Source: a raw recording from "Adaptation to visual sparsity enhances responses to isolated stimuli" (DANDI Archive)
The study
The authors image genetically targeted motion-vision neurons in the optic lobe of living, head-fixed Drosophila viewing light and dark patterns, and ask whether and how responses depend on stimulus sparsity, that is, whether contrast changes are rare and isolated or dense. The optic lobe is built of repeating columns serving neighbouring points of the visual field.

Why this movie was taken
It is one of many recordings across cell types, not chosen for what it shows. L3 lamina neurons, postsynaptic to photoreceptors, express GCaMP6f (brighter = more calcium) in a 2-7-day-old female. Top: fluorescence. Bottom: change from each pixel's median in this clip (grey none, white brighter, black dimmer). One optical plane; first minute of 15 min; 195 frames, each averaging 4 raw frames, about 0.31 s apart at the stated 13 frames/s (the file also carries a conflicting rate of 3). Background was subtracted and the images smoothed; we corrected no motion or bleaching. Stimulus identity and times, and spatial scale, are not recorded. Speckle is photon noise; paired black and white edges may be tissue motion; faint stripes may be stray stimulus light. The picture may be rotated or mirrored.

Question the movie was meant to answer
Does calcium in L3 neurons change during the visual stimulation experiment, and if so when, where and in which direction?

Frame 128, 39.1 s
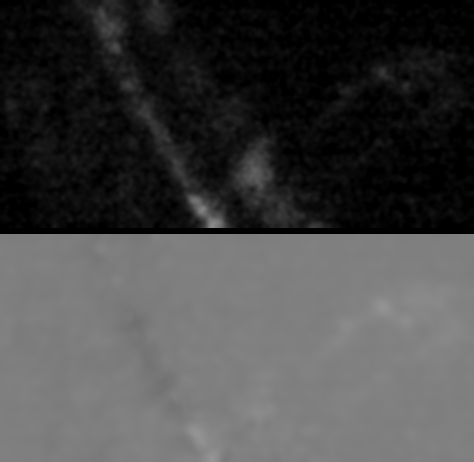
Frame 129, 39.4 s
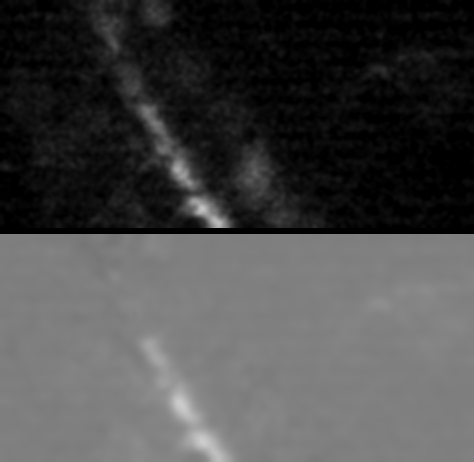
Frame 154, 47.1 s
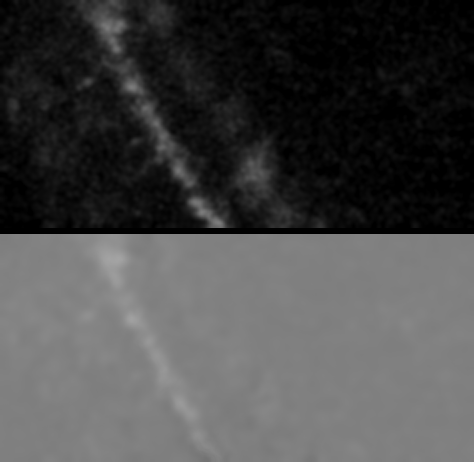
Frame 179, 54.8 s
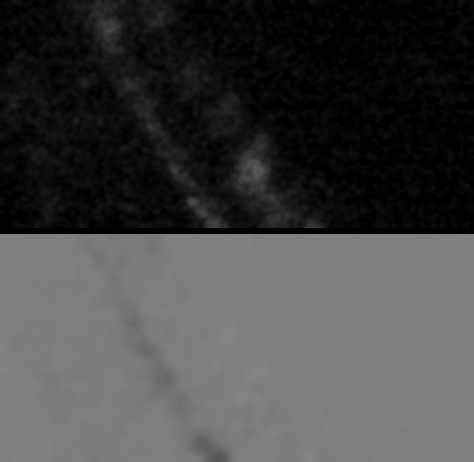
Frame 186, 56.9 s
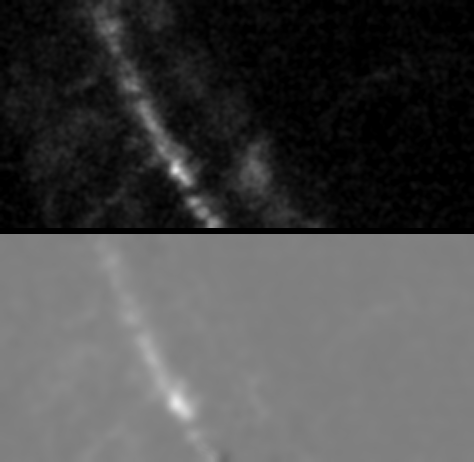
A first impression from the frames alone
A remote process brightens around travelling responses but not in full-field dark. Seen: a curved structure appears at 38.8-39.1 s, just before the near-end L3 terminals rise, weakens by 39.4 s, and returns faintly at 56.9 s. It is not evident during the shared dark highs (0.0, 13.5, 18.5, 59.7 s), when the row is at its brightest. Those two travelling responses run in opposite directions, yet at 56.9 s the arch is visible before the near-end terminals peak, so it does not behave like the next column beyond the near end. Inference: it could be a labelled process of another cell type, or of L3 columns viewing elsewhere, that prefers local or moving features. Stray light or reflection from a moving stimulus is the main alternative, and the second sighting is near the noise.

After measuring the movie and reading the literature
A faint extra fibre answers only some sweeps
Beside a row of fly visual nerve endings, a normally invisible fibre lit up during three of four travelling responses but not measurably during the row's strongest shared brightenings; a similar fibre did so for two of four in a second fly, so it is probably another labelled nerve cell, though which cell and what drives it were not tested.

First, what could not be tested. No stimulus record, z-stack, red channel or laser-off recording exists here, and the source paper could not be opened. Cell identity and stimulus preference are therefore inferences.

The reported process is real signal. A mask drawn at 39 s peaks at z=32 (frame 128) and recovers two further events: 47 s (z=9.4), which the first reader missed, and 57 s (z=7.5), which that reader called near noise. On a thinner line, all three exceed the maximum expected from 150 displaced lines, and no other frame does. So it brightens in three of the row's four travelling responses. At 27 s it does nothing, though the row responds strongly and a separate spot lights nearby. Averaging and background subtraction could blunt timing but could not draw a branching curve.

It is unusual for when it is quiet. Across seven early onsets the row gains about 600 units and the arch changes by no more than 2, within error. A second measure gives +1.9 +/- 1.6 against a 76-unit peak, and the row's brightest frames average z=0.28 +/- 0.14. A very weak response therefore remains possible; a comparable one does not. The lead over the near-end terminals holds clearly in one of three events.

Two other flies show a fibre in a similar place. In rec_16123819 it brightens in two of four row responses. In rec_16123720 it flickers on-off-on between single frames with no row response to match, which looks like movement through the plane. That counts as anatomy only, and it makes axial motion a serious rival. In the main movie, row far and mid parts barely change at frames 127-128 while the arch is at its brightest, and the decay is gradual, so I favour calcium there. The static patch does brighten at 128 and 186, a point on the other side.

Which cell? In Tm3 and Tm1 movies cell bodies lie at left and neurites run right; Tm3 axons share the fibre's slant. If orientation is shared, the fibre lies beyond layer M3, where L3 ends, and is probably an off-target columnar neuron in the 0595 line. If the image is mirrored, L3 processes viewing another point remain possible.

Nearest opened work, PMC8967382, images L3 terminals with another driver and uses 0595 for behaviour; the passages read mention no such fibre. Extra cells in driver lines are ordinary. What is left is a modest lead: one fibre, three of four responses in one fly and two of four in another, without a known cause.

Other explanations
1. L3 axons or other L3 processes viewing elsewhere (about 20-25%). For: driven with row responses; 39 s lead fits a site past the near end. Against: order differs at 47 s; no clear response in bright phases that drive all three thirds of the row; location. Gains if the image is mirrored relative to the Tm movies.
2. Axial movement bringing a steady fibre into plane, perhaps a flinch to the stimulus (about 10% for the main movie; likely for rec_16123720). For: on-off-on flicker in rec_16123720; patch brightens at 128 and 186. Against: row far and mid parts unchanged at frames 127-128; gradual decay over 4-5 frames; large in-plane shifts at 93, 101, 132, 180 bring no arch. No z-stack or red channel to test it.
3. Stray stimulus light or reflection (under 3%). For: horizontal stripes at frame 129. Against: raster light gives stripes, not a fine branching curve repeated three times; a local surround was subtracted. No laser-off or unlabelled recording to test it.
4. Noise (under 1%): exceeds 150-line maximum null at all three events.
5. L3 bleed-through: the row's largest onsets give no detectable arch signal.
6. A response to darkness too weak to detect: not excluded below roughly 5 raw units.

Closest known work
Nearest opened: PMC8967382 (passages). Same: L3 neurons, GCaMP6f imaging of L3 axon terminals, and the L3-0595 driver. Different: 0595 was used for behaviour and another driver (MH56) for imaging; the passages read mention no extra fibre. Left as new: a remote fibre in this 0595-labelled preparation with transients in 3 of 4 row responses.
PMC11450186 (passages): GCaMP6f in L3 terminals with moving OFF edges; no remote process in the passages seen.
PMC10115446 (passages): T3 columnar cells respond to moving bars but also to flicker; no evidence that this fibre is T3.
PMC13211874 (opened, no match). PMC8371135, PMC5293491: not opened, leads only.

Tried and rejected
Noise (150 displaced lines; flipped mask). In-plane motion. Bleed-through (onset average). 'Every travelling response evokes it': rejected, 3 of 4 here and 2 of 4 in rec_16123819. 'Always before the near end': rejected, 1 of 3. Retinotopic order inside the arch: bootstrap supports lower-before-upper at 47 s only, 1 of 3. Calcium response in rec_16123720: withdrawn after the on-off-on flicker. Processing: 4-frame averaging, 1 px smoothing and background subtraction could blunt timing or hide weak signals (6.6-12% of fibre-line pixels sit at the display floor) but could not draw a branching curve; it is in the top panel as well as the median-difference panel.

